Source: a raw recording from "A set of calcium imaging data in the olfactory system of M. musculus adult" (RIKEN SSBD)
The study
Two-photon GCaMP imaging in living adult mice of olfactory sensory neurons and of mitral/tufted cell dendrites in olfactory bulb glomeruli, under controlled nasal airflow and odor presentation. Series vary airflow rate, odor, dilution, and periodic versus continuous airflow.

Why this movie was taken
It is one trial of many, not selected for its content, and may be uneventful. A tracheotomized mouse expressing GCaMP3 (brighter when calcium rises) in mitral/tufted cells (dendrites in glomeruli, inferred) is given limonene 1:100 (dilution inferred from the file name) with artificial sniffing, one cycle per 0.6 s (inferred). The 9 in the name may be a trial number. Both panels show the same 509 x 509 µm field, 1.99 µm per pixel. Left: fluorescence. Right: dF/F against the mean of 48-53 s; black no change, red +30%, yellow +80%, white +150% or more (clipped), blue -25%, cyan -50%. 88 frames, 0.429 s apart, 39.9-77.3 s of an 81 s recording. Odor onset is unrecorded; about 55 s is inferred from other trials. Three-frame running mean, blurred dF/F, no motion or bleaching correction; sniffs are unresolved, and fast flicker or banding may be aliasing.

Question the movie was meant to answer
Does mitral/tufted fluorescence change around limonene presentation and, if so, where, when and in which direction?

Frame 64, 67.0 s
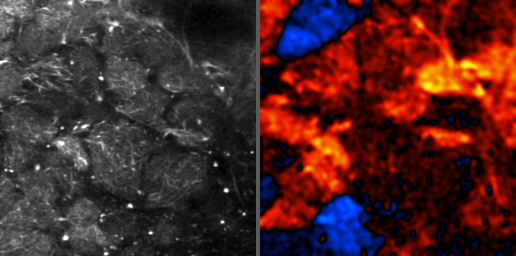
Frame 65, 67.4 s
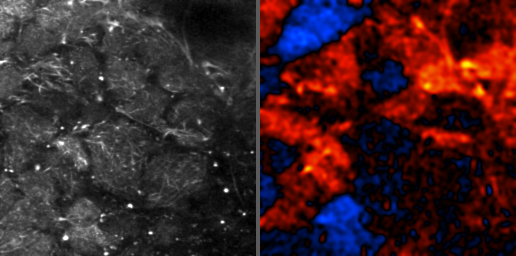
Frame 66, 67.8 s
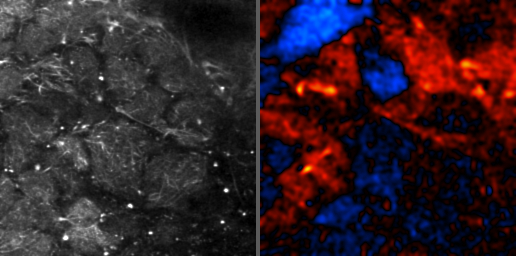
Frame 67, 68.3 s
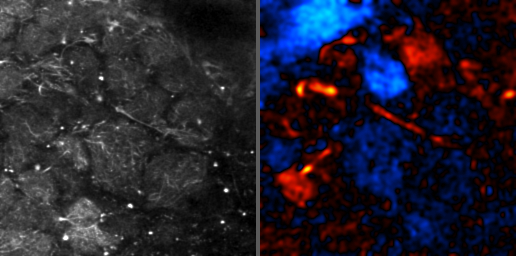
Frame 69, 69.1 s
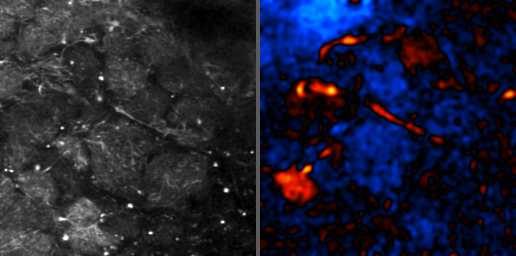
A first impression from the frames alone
An odor-excited glomerulus reverses sign at offset and undershoots for about two seconds. Seen: limonene excites these tufts to about 40%. They fall in step at 67.4-68.3 s to about 25% below reference within sharp glomerular borders, then mostly recover by 70.4 s. Raw fluorescence dims and returns. The excitation alone, if it simply ended, would stop at baseline. The sniff-driven cluster recovers at the same moment, so a general airflow pause is a poor explanation. Inference: offset inhibition, an after-depression, or a receptor-specific pause in airflow-driven input. This glomerulus flickers with the sniff at rest, so it has tonic drive to lose.

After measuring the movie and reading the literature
An odor-excited glomerulus dips briefly when limonene ends
In one recording, when the response to limonene ended, one small unit of the mouse smell center that the odor had excited dropped about a third below its resting level for roughly two seconds, and so did a second area that the odor had mildly suppressed.

What cannot be said comes first. This is one trial with no valve record, clean-air switch, repeat or receptor-axon imaging, so the cause is untested.

What is seen: one central glomerulus of mitral/tufted dendrites, excited by limonene (+0.20 late in the odor), falls to -0.35 at 68.3 s, stays more than 10% down for about 2.5 s and returns to -0.04. The step is 0.49, against 0.067 for the largest comparable change before odor. The first reader's 25% was an underestimate.

By a fixed criterion 3 of 13 ROIs show a transient dip: this one and two in the NW area, perhaps one or two glomeruli, which the odor had suppressed. So the sign reversal is 1 of 13. The big lower and eastern glomeruli fall below reference but do not recover, and are not counted.

Could processing make it? The three-frame running mean blurs and shallows steps but cannot create an undershoot from a fall to baseline. It does mix with aliased sniffs; with the mean undone, the trough is about -0.4 for roughly 1.3 s, against a resting minimum of -0.17. The excerpt starts at 39.9 s, and the reference window precedes odor; drift is excluded by recovery. Gamma inversion and unsubtracted detector offset affect the size, not the sign. Registration is constant and the border is sharp, although structural correlation inside the glomerulus falls to 0.80 at the trough.

What may explain it: all 3 dips lie among the 7 ROIs with higher resting sniff flicker, 0 of 6 in the others. Depth follows flicker (rho -0.76 with NW merged), and the tile correlation (-0.50) exceeds all 440 spatial shifts. Against this, 4 of those 7 do not dip transiently, including the strongly flickering southern cluster. Plateau also correlates with trough over the field, and the flicker relation may be a floor effect. The fit inside the dip finds the central flicker at normal gain, which does not favor total silencing, but covers about two cycles.

A general airflow pause is unlikely, as flicker continues in the 3 ROIs fitted after offset, with a phase shift in the southern one. Offset inhibition fits NW; after-depression of receptor neurons fits the southern exception. I cannot choose. The first reader's list stands as inference.

The nearest opened paper, PMC8059884, links mitral/tufted suppression to reduced glutamate, without this post-offset reversal in the passages read. The likely source paper could not be opened. Offset inhibition is a familiar idea (established knowledge), so this is a new case of a known kind.

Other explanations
1. Axial motion or focus, 0.03: sharp border, constant registration, southern cluster at rest in the trough frame; against my reading, local correlation falls to 0.80. No structural channel exists to exclude it fully.
2. Airflow change at the valve, 0.1. A general pause is unlikely: in 3 of 3 ROIs fitted over frames 68-77 (southern, big lower, western) the aliased flicker continues at 0.021-0.027, but with a phase shift in the southern one (47 against about 75 degrees), which could reflect a small change in sniff timing. A change acting on some receptors is untested.
3. Odor tail crossing an inhibitory range, 0.05: no convincing dip at onset (-0.08, about 2 sd), though a fast onset could hide one.
4. Drift or bleaching, 0.01: the trace recovers to -0.04.
5. Aliased sniff trough at offset, 0.01 as sole cause: deepens the trough but -0.41 exceeds the resting -0.17.
6. Intrinsic mitral/tufted after-hyperpolarisation alone: weak, because the NW ROIs dip without a sustained excitation; still possible for the central glomerulus.

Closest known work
Nearest opened: PMC8059884 (by keyword), mitral/tufted glomerular imaging with glutamate. Same: suppression below baseline, often with glutamate falling below baseline, attributed to OSN adaptation, receptor-level inhibition or loss of external tufted drive. Differs: the passages read score suppression from odor onset to 0.5 s after offset, not a reversal after offset. Left as new, at most: in one trial, a brief post-offset dip in an excited glomerulus, shared with a suppressed area and tied to resting sniff flicker.
PMC3578271 (opened by keyword): juxtaglomerular OFF calcium rises, checked with three durations; other cells, opposite sign, a possible source of inhibition. PMC5960692 (opened by keyword): Drosophila post-odor patterns differ from odor patterns. PMC8127944 (opened by keyword): cites rebound excitation in tufted cells, opposite sign. PMC3610170 (opened by keyword): offset responses in awake mice can reflect sniff bursts; here sniffing is artificial. PMC4463813 (not opened, abstract): mitral after-hyperpolarisation. PMC4219419, PMC11908152, PMC8275716, PMC8474650, PMC6367436 (opened by keyword): no match for the offset words; not proof of absence.

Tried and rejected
Registration first failed on a library argument, repeated in a check. Whether sniff flicker persists inside the dip is undecided: gain 1.09 central, 0.54 NW over about two alias cycles. A central gain near 1 speaks, if anything, against a complete loss of sniff-driven input in frames 68-75. GCaMP deconvolution with assumed constants amplifies noise and is not relied on. The idea that excitation alone sets the undershoot fails: NW was suppressed and the hottest region (+1.12) has no dip. The first version counted the big lower and eastern glomeruli as sharing the dip; under a transience criterion they do not. The last literature search was refused, the quota being used.

